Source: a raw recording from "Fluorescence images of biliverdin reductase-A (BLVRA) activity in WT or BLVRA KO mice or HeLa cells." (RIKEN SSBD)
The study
BLVRA converts biliverdin to bilirubin. The calcium indicator NIR-GECO1 needs biliverdin as its chromophore. SV40 large T-immortalised mouse embryonic fibroblasts, wild-type or Blvra-/-, were filmed before and after 1 uM ionomycin, a calcium ionophore.

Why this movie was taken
It is one of several Blvra-/- recordings made alongside wild-type controls that also received ionomycin. Left, grey: NIR-GECO1 (635 nm excitation), an inverse indicator that dims when calcium rises; weak signal may include autofluorescence. Right, green: free EGFP (488 nm) in the same field, an expression reference and not a calcium sensor. Single confocal plane, 20x, 1.242 um/pixel; 40 frames, 0 to 876 s, about 20-25 s apart. Treatment and its time are inferred: between the third and fourth frames (43-67 s), where the raw field jumped by 137 um. The jump was removed by translation and cropping, but focus may also have shifted. Light smoothing, fixed contrast per channel, gamma 0.7, no bleach correction; brightness cannot be compared between panels or movies.

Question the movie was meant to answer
In cells lacking BLVRA, does NIR-GECO1 signal change after ionomycin, when and in which cells, and does EGFP change too?

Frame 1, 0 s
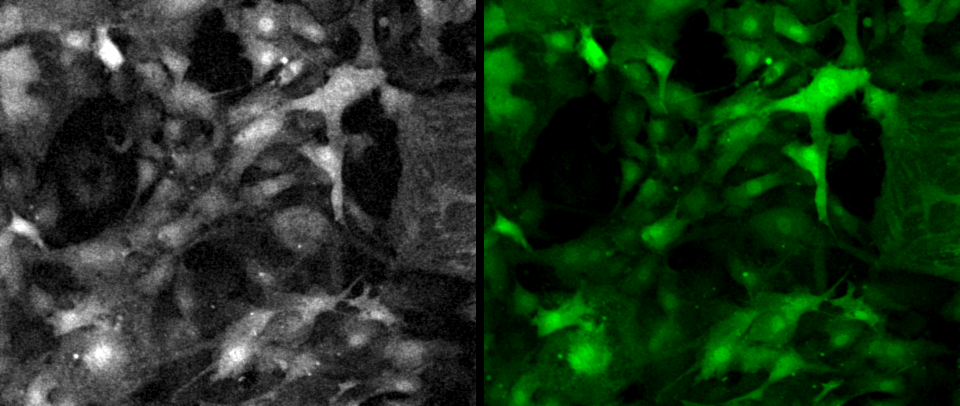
These Blvra-/- fibroblasts lack the enzyme that reduces biliverdin to bilirubin. Heme oxygenase normally makes biliverdin from heme, so without BLVRA more of it should remain to enter NIR-GECO1 as its chromophore. Each cell's near-infrared signal therefore depends on how much sensor it makes, how much of that sensor holds biliverdin, and how much calcium is bound, since calcium dims it. Resting fibroblasts generally hold cytosolic calcium near 100 nM by pumping it out of the cell and into the ER. Ionomycin will carry calcium across these membranes, so functional, chromophore-loaded sensor should dim while EGFP stays steady.

Before the inferred treatment, the cells form a crowded, partly overlapping layer of spindle-shaped, branched and broadly spread fibroblasts, with some gaps. Many already give NIR-GECO1 signal above the dark gaps, consistent with chromophore-loaded sensor at low calcium, though autofluorescence may contribute in the faintest cells. Expression varies widely: the large branched cell is strong in both channels, with its nucleus discernible, whereas a neighbouring spindle cell is bright for NIR-GECO1 but only moderate for EGFP. Such mismatches could reflect unequal sensor expression, biliverdin loading or resting calcium; one frame cannot separate these.

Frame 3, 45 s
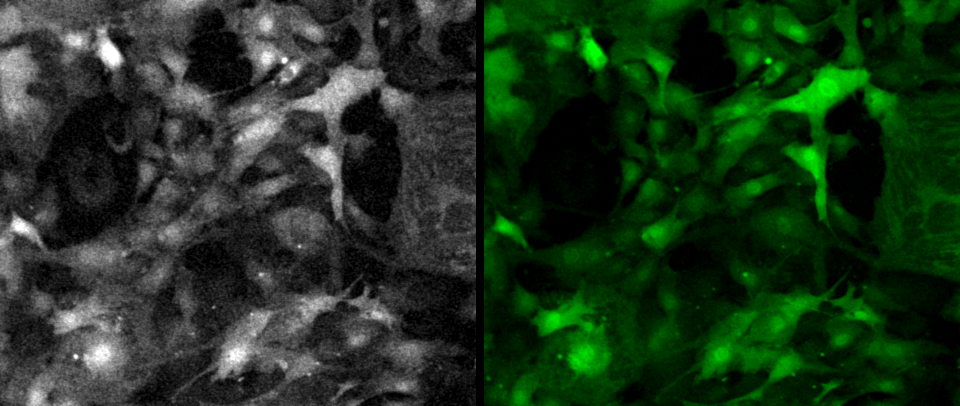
The fibroblasts hold a steady resting state through the last frame before the inferred ionomycin addition. NIR-GECO1 stays at about the same level in the large branched cell, its spindle neighbour and the bright cells in the lower layer. Any slight fading in the weaker cells is within frame-to-frame noise, and EGFP is also steady. Calcium leak and pump-driven removal are therefore probably balanced, with no sustained rise across the layer. Brief transients could fall between frames 22 s apart, and sensor already saturated with calcium would also look stable.

The differences between cells persist, which fits stable differences in expression, chromophore loading or resting calcium better than passing calcium spikes.

The large dark oval area is not an empty gap: it seems to hold a broad, flat cell, since a faint nucleus-like ring shows in the NIR-GECO1 channel with almost no EGFP. Its signal may be mostly autofluorescence, so it would be a poor cell for judging calcium.

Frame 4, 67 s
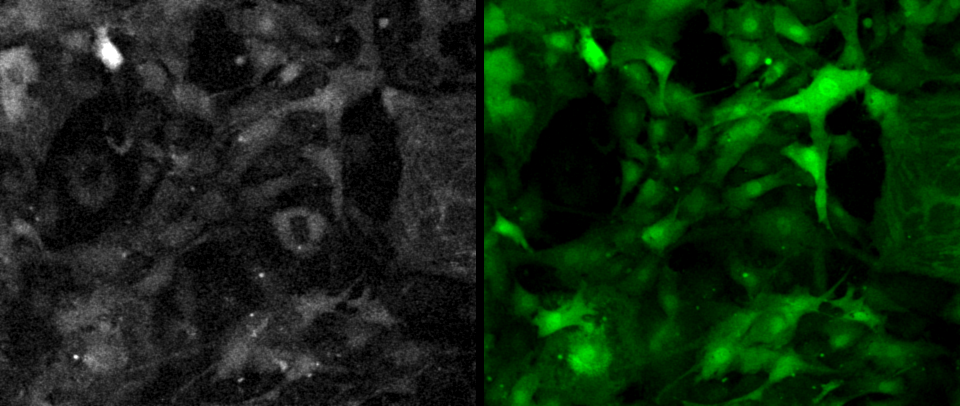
Calcium has probably flooded the cytosol of most fibroblasts, dimming NIR-GECO1 across the layer within a single interval. The large branched cell, its spindle neighbour and the bright lower cells lose much of their near-infrared signal, while EGFP keeps nearly the same brightness and outlines. That argues against cell loss or a large focus shift, and the steady earlier frames argue against bleaching. Ionomycin probably releases ER calcium and lets more in from outside faster than pumps can remove it; these frames cannot separate the two sources. The drop also shows that these Blvra-/- cells hold working, chromophore-loaded sensor.

The response is uneven. The compact cell at the upper left stays bright, so it may not have responded, or its display may be saturated. In the rounded central cell, the nucleus darkens but a perinuclear ring remains, probably autofluorescent organelles or calcium-insensitive signal. The broad flat cell's faint ring persists, supporting autofluorescence there.

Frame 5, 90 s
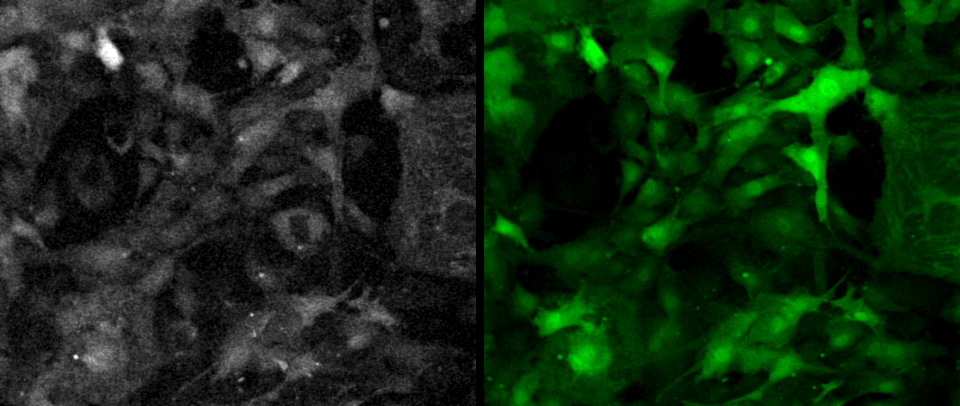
Calcium is probably starting to fall from its ionomycin peak in many fibroblasts, because NIR-GECO1 partly recovers across the layer while EGFP stays nearly constant. Cells that had almost vanished reappear: the small triangular cell beside the broad flat cell, the slender spindle above the rounded central cell and several cells along the upper edge. About a fifth to a quarter of the typical loss returns in this one interval, so recovery begins promptly but is slower than the drop. Once the initial release from stores is spent, plasma-membrane pumps, and perhaps mitochondrial uptake, could begin to outpace the remaining entry; ER refilling would be hampered while ionomycin keeps that membrane leaky.

The rebound argues against bleaching or loss of chromophore as the cause of the earlier dimming. It is not shared by all: the body of the large branched cell, the compact cell with finger-like projections in the lower left and the bright spindle at the left edge stay near their minimum. The rings in the rounded and broad flat cells hold steady, which fits autofluorescence or calcium-insensitive signal. The compact upper-left cell, spared in the previous frame, now dims as its saturated core shrinks, although its EGFP also dips a little; its calcium may be rising later than its neighbours'.

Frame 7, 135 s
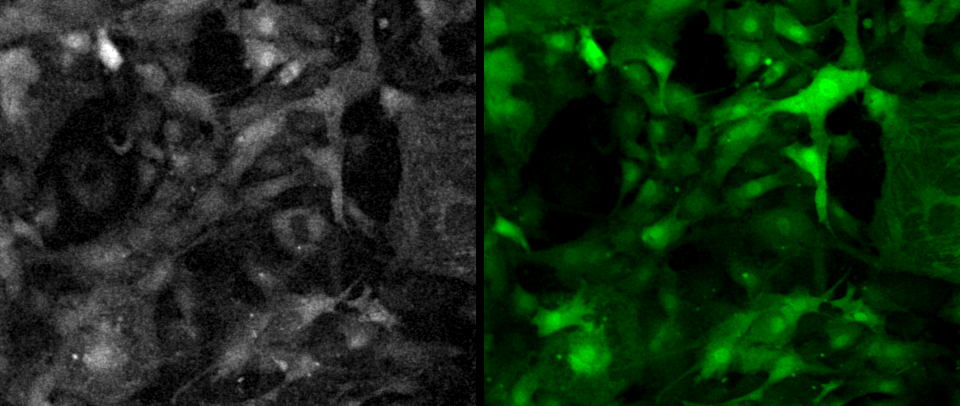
Many fibroblasts are probably still lowering their cytosolic calcium, since NIR-GECO1 keeps brightening gradually over these 45 s while EGFP stays nearly constant. The spindle cell left of the large branched cell, the lower process beside that cell, the broad bright-centred cell in the lower left and the cells along the upper edge all gain signal. In one upper-edge cell and a small cell right of the broad flat cell, a compact, round area, probably the nucleus, becomes clearer, as expected if nuclear calcium falls with cytosolic calcium through the nuclear pores. Extrusion therefore seems to outpace continuing ionomycin-driven entry, perhaps because calmodulin relieves autoinhibition of plasma-membrane calcium pumps [PMC6255812], a modulation that in other cells takes tens of seconds to develop [PMC11234650].

The rings in the rounded central and broad flat cells stay level, which again suggests a mostly calcium-insensitive source with little bleaching. Recovery differs between neighbours: the body of the large branched cell, the compact cell with finger-like projections and the elongated lower-middle cell hardly gain. The compact upper-left cell goes the other way, its NIR-GECO1 still falling at the unsaturated margins, as if its calcium rise were slower and smaller.

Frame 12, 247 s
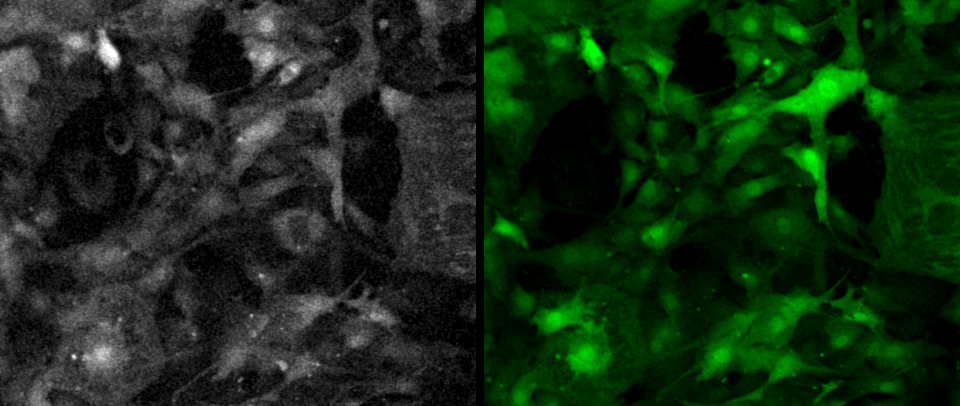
Recovery is slowing as most fibroblasts approach a balance between ionomycin-driven calcium entry and pump-driven removal, but it has not stopped. Over these 112 s the typical NIR-GECO1 signal, relative to EGFP, climbs only from about 65% to about 70% of its starting level, where the first minute of recovery brought it up from about 40%. The spindle cell left of the large branched cell and the broad bright-centred cell still brighten clearly, and the upper-edge cells a little, while EGFP is steady. Because the ionophore presumably keeps membranes leaky, this level need not mean that resting calcium has been restored, and slow bleaching could hide some recovery. No synchronous second rise or repeated oscillation is apparent at this sampling.

Several cells have not shared in the recovery: the large branched cell's body stays near a quarter of its starting signal, and the compact cell with finger-like projections and the left-edge spindle stay near a third. Their calcium may still be high, or their remaining signal may be largely calcium-insensitive.

The rounded central cell's nucleus becomes less dark relative to its perinuclear ring. Nuclear calcium may be falling slowly there, although a small change in the plane through the nucleus could also explain it.

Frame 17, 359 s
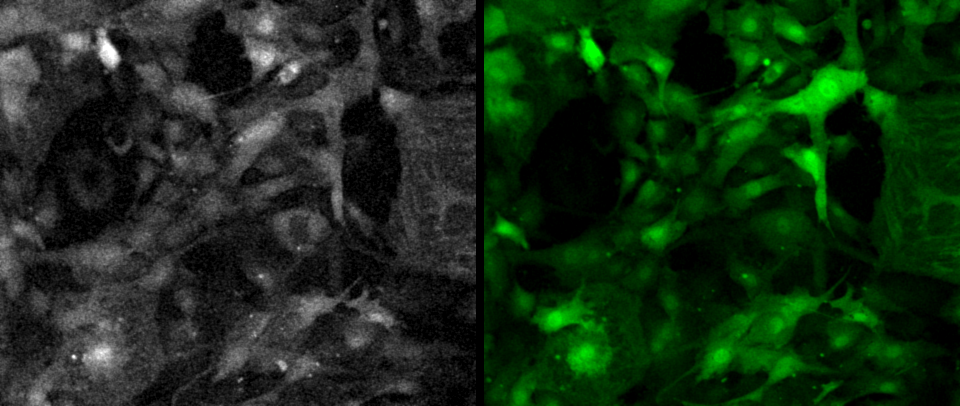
Many fibroblasts are still recovering slowly rather than simply holding a new calcium balance. NIR-GECO1 in the upper-edge cells and the broad bright-centred cell rises by roughly a tenth over these 112 s, and the spindle cell left of the large branched cell gains slightly, while EGFP is steady. The small triangular cell beside the broad flat cell and the left-edge spindle also begin to gain signal. Five minutes after the inferred ionomycin addition, removal therefore probably still slightly exceeds the continuing leak, with no delayed calcium overload across the layer. The body of the large branched cell stays near a quarter of its starting level, so its calcium may remain high. The cells keep their spread shapes and EGFP, so there is no sign of widespread rounding or membrane rupture.

The rounded central cell's nucleus brightens a little further by about 311 s and then darkens again relative to its perinuclear ring. Its nuclear calcium may have dipped and risen again, but movement of the nucleus through the focal plane would look similar in this one cell.

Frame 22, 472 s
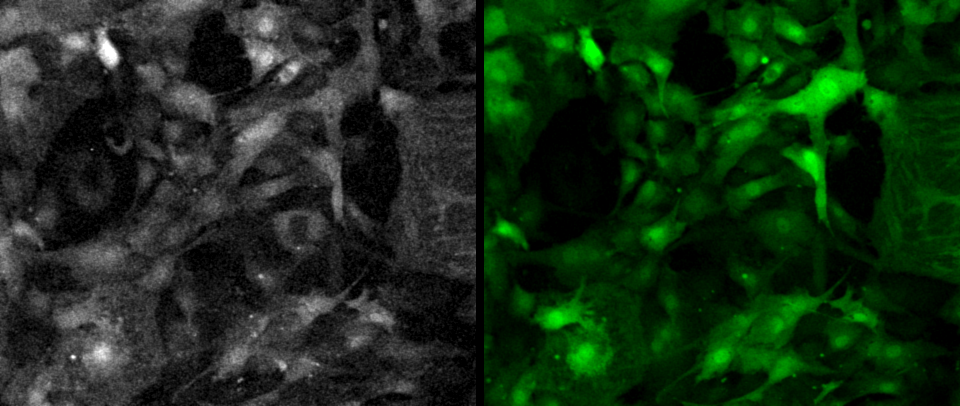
Early-recovering fibroblasts are nearing a calcium plateau, while several slow ones are only now recovering. In the upper-edge cells and the spindle left of the large branched cell, NIR-GECO1 changes little, with EGFP steady, so removal and leak nearly balance there. The compact cell with finger-like projections, the left-edge spindle, the elongated lower-middle cell and the small triangular cell instead gain NIR-GECO1 without a matching EGFP gain, probably because their calcium is falling late. The large branched cell's body remains near a quarter of its starting signal. Nearly seven minutes after the inferred addition there is still no second shared rise; neighbours instead clear calcium on very different schedules, perhaps because their pump capacity or ionophore-driven leak differs.

Cell shape also changes locally. In the lower left, the compact cell's dark notch beside the broad, bright-centred cell sharpens, and its thin upward process becomes more distinct in NIR-GECO1. Calcium-calmodulin can activate myosin light-chain kinase and make fibroblasts contract, so mild retraction is possible; ordinary motility is equally plausible.

The rounded central cell's nucleus darkens a little further inside its ring, giving no sign of a lasting nuclear calcium fall.

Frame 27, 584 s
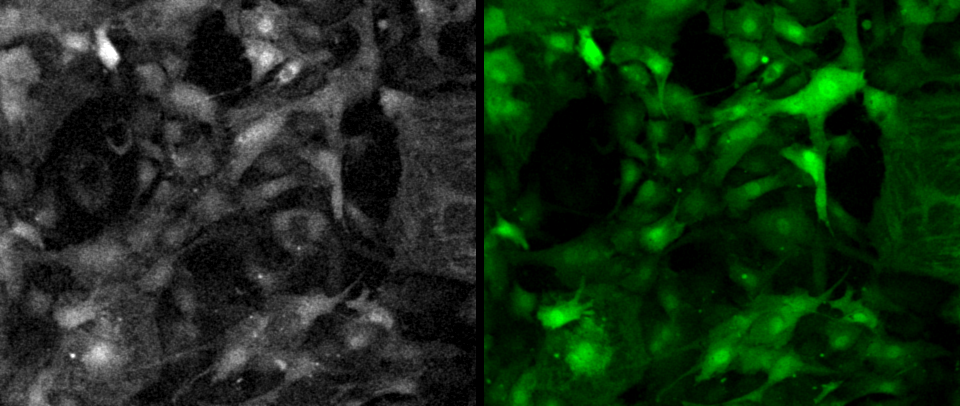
Most fibroblasts now hold a calcium plateau more than eight minutes after the inferred ionomycin addition. The typical NIR-GECO1 signal, relative to EGFP, sits near three quarters of its starting level with little further change, so pumping and leak are probably close to balance, without a delayed shared overload. The large branched cell's body is still near a quarter. A minority keep recovering: the compact cell with finger-like projections gains most, and the small triangular cell, the left-edge spindle and the lower process beside the large branched cell gain less. In the compact cell NIR-GECO1 rises far more than EGFP, so thickening alone does not explain it and its calcium is probably falling.

That compact cell, above the broad bright-centred cell, is also changing shape. The tail that bridged toward the broad cell thins and separates, its lower edge retracts by about 2 to 3 um, and its finger-like projections stand out more clearly in EGFP. This could be edge retraction leaving thin attached fibres, with cytoplasm drawn into the body. Its neighbours and the fibre-like texture at the right edge change little, so focus drift is an unlikely main cause.

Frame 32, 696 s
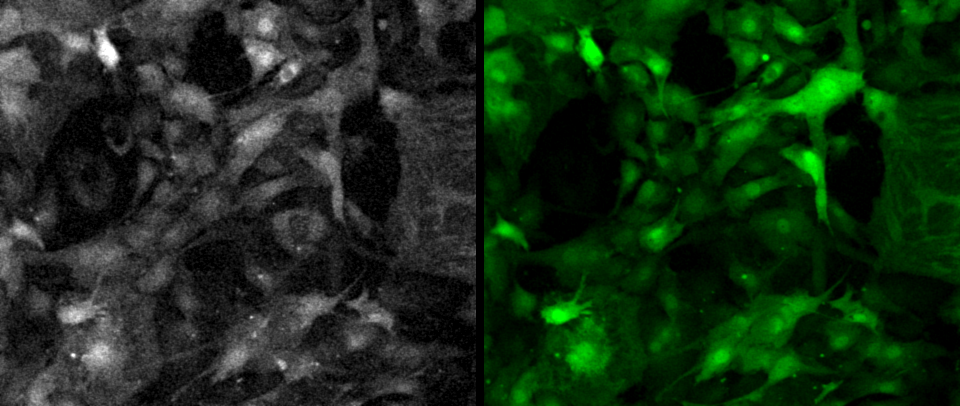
Most fibroblasts are still holding the calcium plateau more than ten minutes after the inferred ionomycin addition. NIR-GECO1 in the large branched cell, its spindle neighbour and the upper-edge cells stays within the flicker, and EGFP is steady, so leak and removal probably remain matched. Slow bleaching could still hide a slight recovery. A few slow cells continue upward, including the left-edge spindle and the elongated lower-middle cell, so their calcium is probably still falling.

The compact cell above the broad, bright-centred cell keeps both recovering and remodelling. Its NIR-GECO1 again rises more than its EGFP, and its lower edge draws in by about another 4 um while its finger-like projections and longer upward process become clearer. Its edge may be retracting and leaving attached fibres. Actomyosin contraction is one possible cause, but the shape changes while the sensor suggests falling rather than rising calcium, so a direct calcium trigger at this moment is not shown. Fine fibres in the broad right-edge cell look much the same, so focus drift explains little of this.

The rounded central cell's nucleus becomes less dark relative to its ring by the end of the interval. EGFP in that nucleus rises too, so falling nuclear calcium and a change in the plane through the nucleus both remain possible.

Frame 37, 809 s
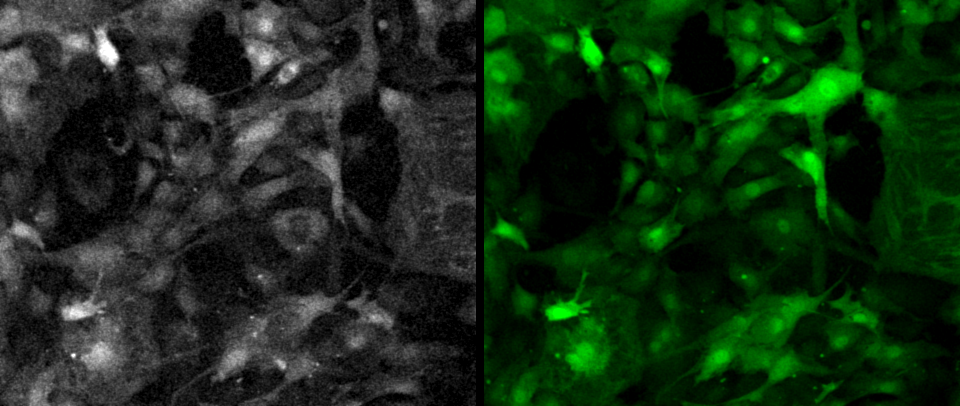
Most fibroblasts still hold the calcium plateau more than twelve minutes after the inferred ionomycin addition. NIR-GECO1 in the large branched cell, its spindle neighbour and the upper-edge cells stays within the flicker and EGFP is steady, so leak and removal probably remain matched.

The compact cell above the broad, bright-centred cell keeps remodelling. Its body becomes flatter-sided and sharper, its lower edge draws in by about another 4 um, and its upward process grows brighter and more distinct, while short finger-like projections persist. Some of the brightening appears in EGFP too, so cytoplasm is probably being gathered into a thicker shape. NIR-GECO1 still gains a little more than EGFP, however, which suggests that calcium is also continuing to fall in this slow cell. Actomyosin contraction drawing in the edge, with cytoplasm filling the remaining process, would fit, but one cell cannot show that ionomycin caused it.

Fine fibres in the broad right-edge cell remain as distinct as before, so the change is local to this cell rather than a shift in focus.

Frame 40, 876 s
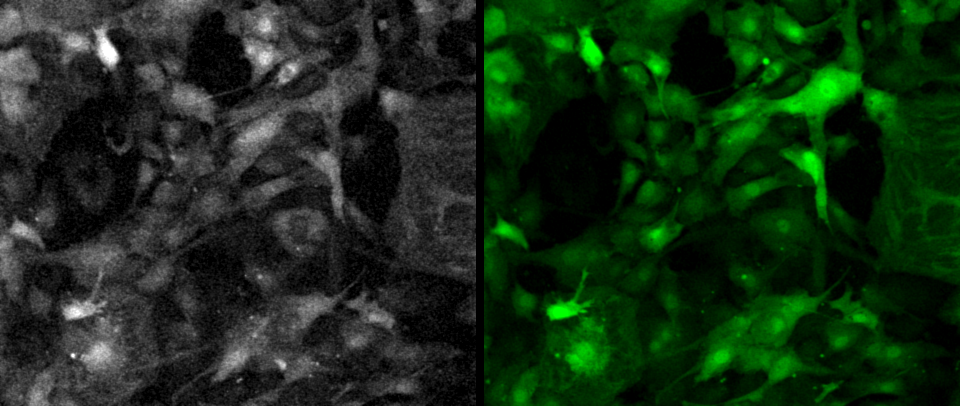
Most fibroblasts end the recording on the same calcium plateau, more than thirteen minutes after the inferred ionomycin addition. NIR-GECO1 in the large branched cell, its spindle neighbour and the lower cells only flickers and EGFP is steady, so leak and removal probably still balance, with no late shared overload or widespread rounding.

The compact cell above the broad, bright-centred cell has largely stopped remodelling: its body, upward process and short projections persist with little net change, and its NIR-GECO1 has also levelled off.

Across the movie, Blvra-/- cells show rapid NIR-GECO1 dimming, a fast partial recovery over about the first minute, a slower recovery lasting until roughly eight minutes, then a plateau near three quarters of the starting signal, without a matching EGFP change in most cells. Recovery was far from uniform: the large branched cell's body barely recovered, whereas a few cells began only after about four to five minutes. Sensor loaded with biliverdin therefore reports a calcium rise in most measurable cells. Whether losing BLVRA improves that loading or alters calcium handling requires comparison with wild-type recordings, and absolute calcium remains unknown.

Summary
These Blvra-/- fibroblasts lack the enzyme that consumes biliverdin, the NIR-GECO1 chromophore. Resting fibroblasts generally keep cytosolic calcium low by pumping it out or into the ER. Ionomycin makes membranes leaky to calcium, and calcium-bound NIR-GECO1 dims. From 0 to 45 s the cells kept a steady signal, which varied widely between neighbours. Between 45 and 67 s, across the inferred addition, most measurable cells dimmed within one frame interval, to typically about 40% of their starting signal, probably because calcium flooded the cytosol. Recovery had begun by 90 s and reached about 65% by 135 s, then slowed to about 70% at 247 s and about 75% by roughly 470 to 580 s, probably as removal caught up with entry. The level then held to 876 s without a shared second rise, repeated oscillation or widespread rounding. Recovery was uneven: the large branched cell's body stayed near a quarter of its starting signal, several upper-edge cells returned to more than 80%, and a few cells began recovering only after about 250 to 300 s. EGFP stayed nearly constant in most cells. Shape changes were local, mainly remodelling of one compact lower-left cell.

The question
In these Blvra-/- cells NIR-GECO1 changes: it dims in nearly all measurable cells between 45 and 67 s, recovers quickly for about a minute and more slowly until about 470 to 580 s, then plateaus. The large branched cell, its spindle neighbour and the bright lower cells show the drop best; upper-edge cells show recovery best. EGFP does not follow, which argues against cell loss, gross defocus or general bleaching as the main cause. The compact upper-left cell is display-saturated in its core, but its margins dim later and less; the faint broad flat cell cannot be judged. Exact onset is unresolved because addition time is inferred and coincides with the field jump.

Two sister Blvra-/- fields also dim and partly recover, to roughly 50 to 60% of their start. In two wild-type fields NIR-GECO1 dims similarly but does not recover, and many cells shrink, bead or fragment. That difference suggests that BLVRA loss, or some difference between the cultures, alters the later response. The wild-type layers are sparser and one shifts focus, brightness cannot be compared between movies, and wild-type signal near background may no longer report calcium. Calcium concentration and the cause of the difference remain unknown without calibration and more replicates.

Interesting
1. Neighbours recover on very different schedules. The large branched cell's body hardly recovers, upper-edge cells recover within a minute or two, and the left-edge spindle, small triangular cell and compact lower-left cell gain only later. Pump capacity, leak or ionophore uptake may differ; bleaching alone fits poorly, since neighbours brighten under the same light. The difference is fairly certain, its cause is not. Add a second calcium indicator, then chelate calcium to test reversibility.

2. The rounded central cell's nucleus dims by 67 s to about a fifth of its signal, while a perinuclear ring loses much less. Calcium-insensitive organelles probably supply much of the ring. The nucleus brightens partly by about 311 s, darkens again, then brightens from about 696 s, when EGFP there also rises, so nuclear calcium changes and nuclear movement cannot be separated. Confidence is moderate for the pattern, low for the cause. Image z-stacks with a nuclear-targeted indicator and sensor-free cells.

3. The compact lower-left cell recovers late while it remodels. From about 311 s its NIR-GECO1 rises roughly threefold but EGFP only by about a third, so calcium is probably falling as cytoplasm is gathered; its lower edge retracts about 11 um between 472 and 876 s, leaving a thin process and finger-like projections. Remodelling and delayed recovery are fairly likely, a link to ionomycin uncertain. Compare vehicle controls, z-stacks and myosin inhibition.

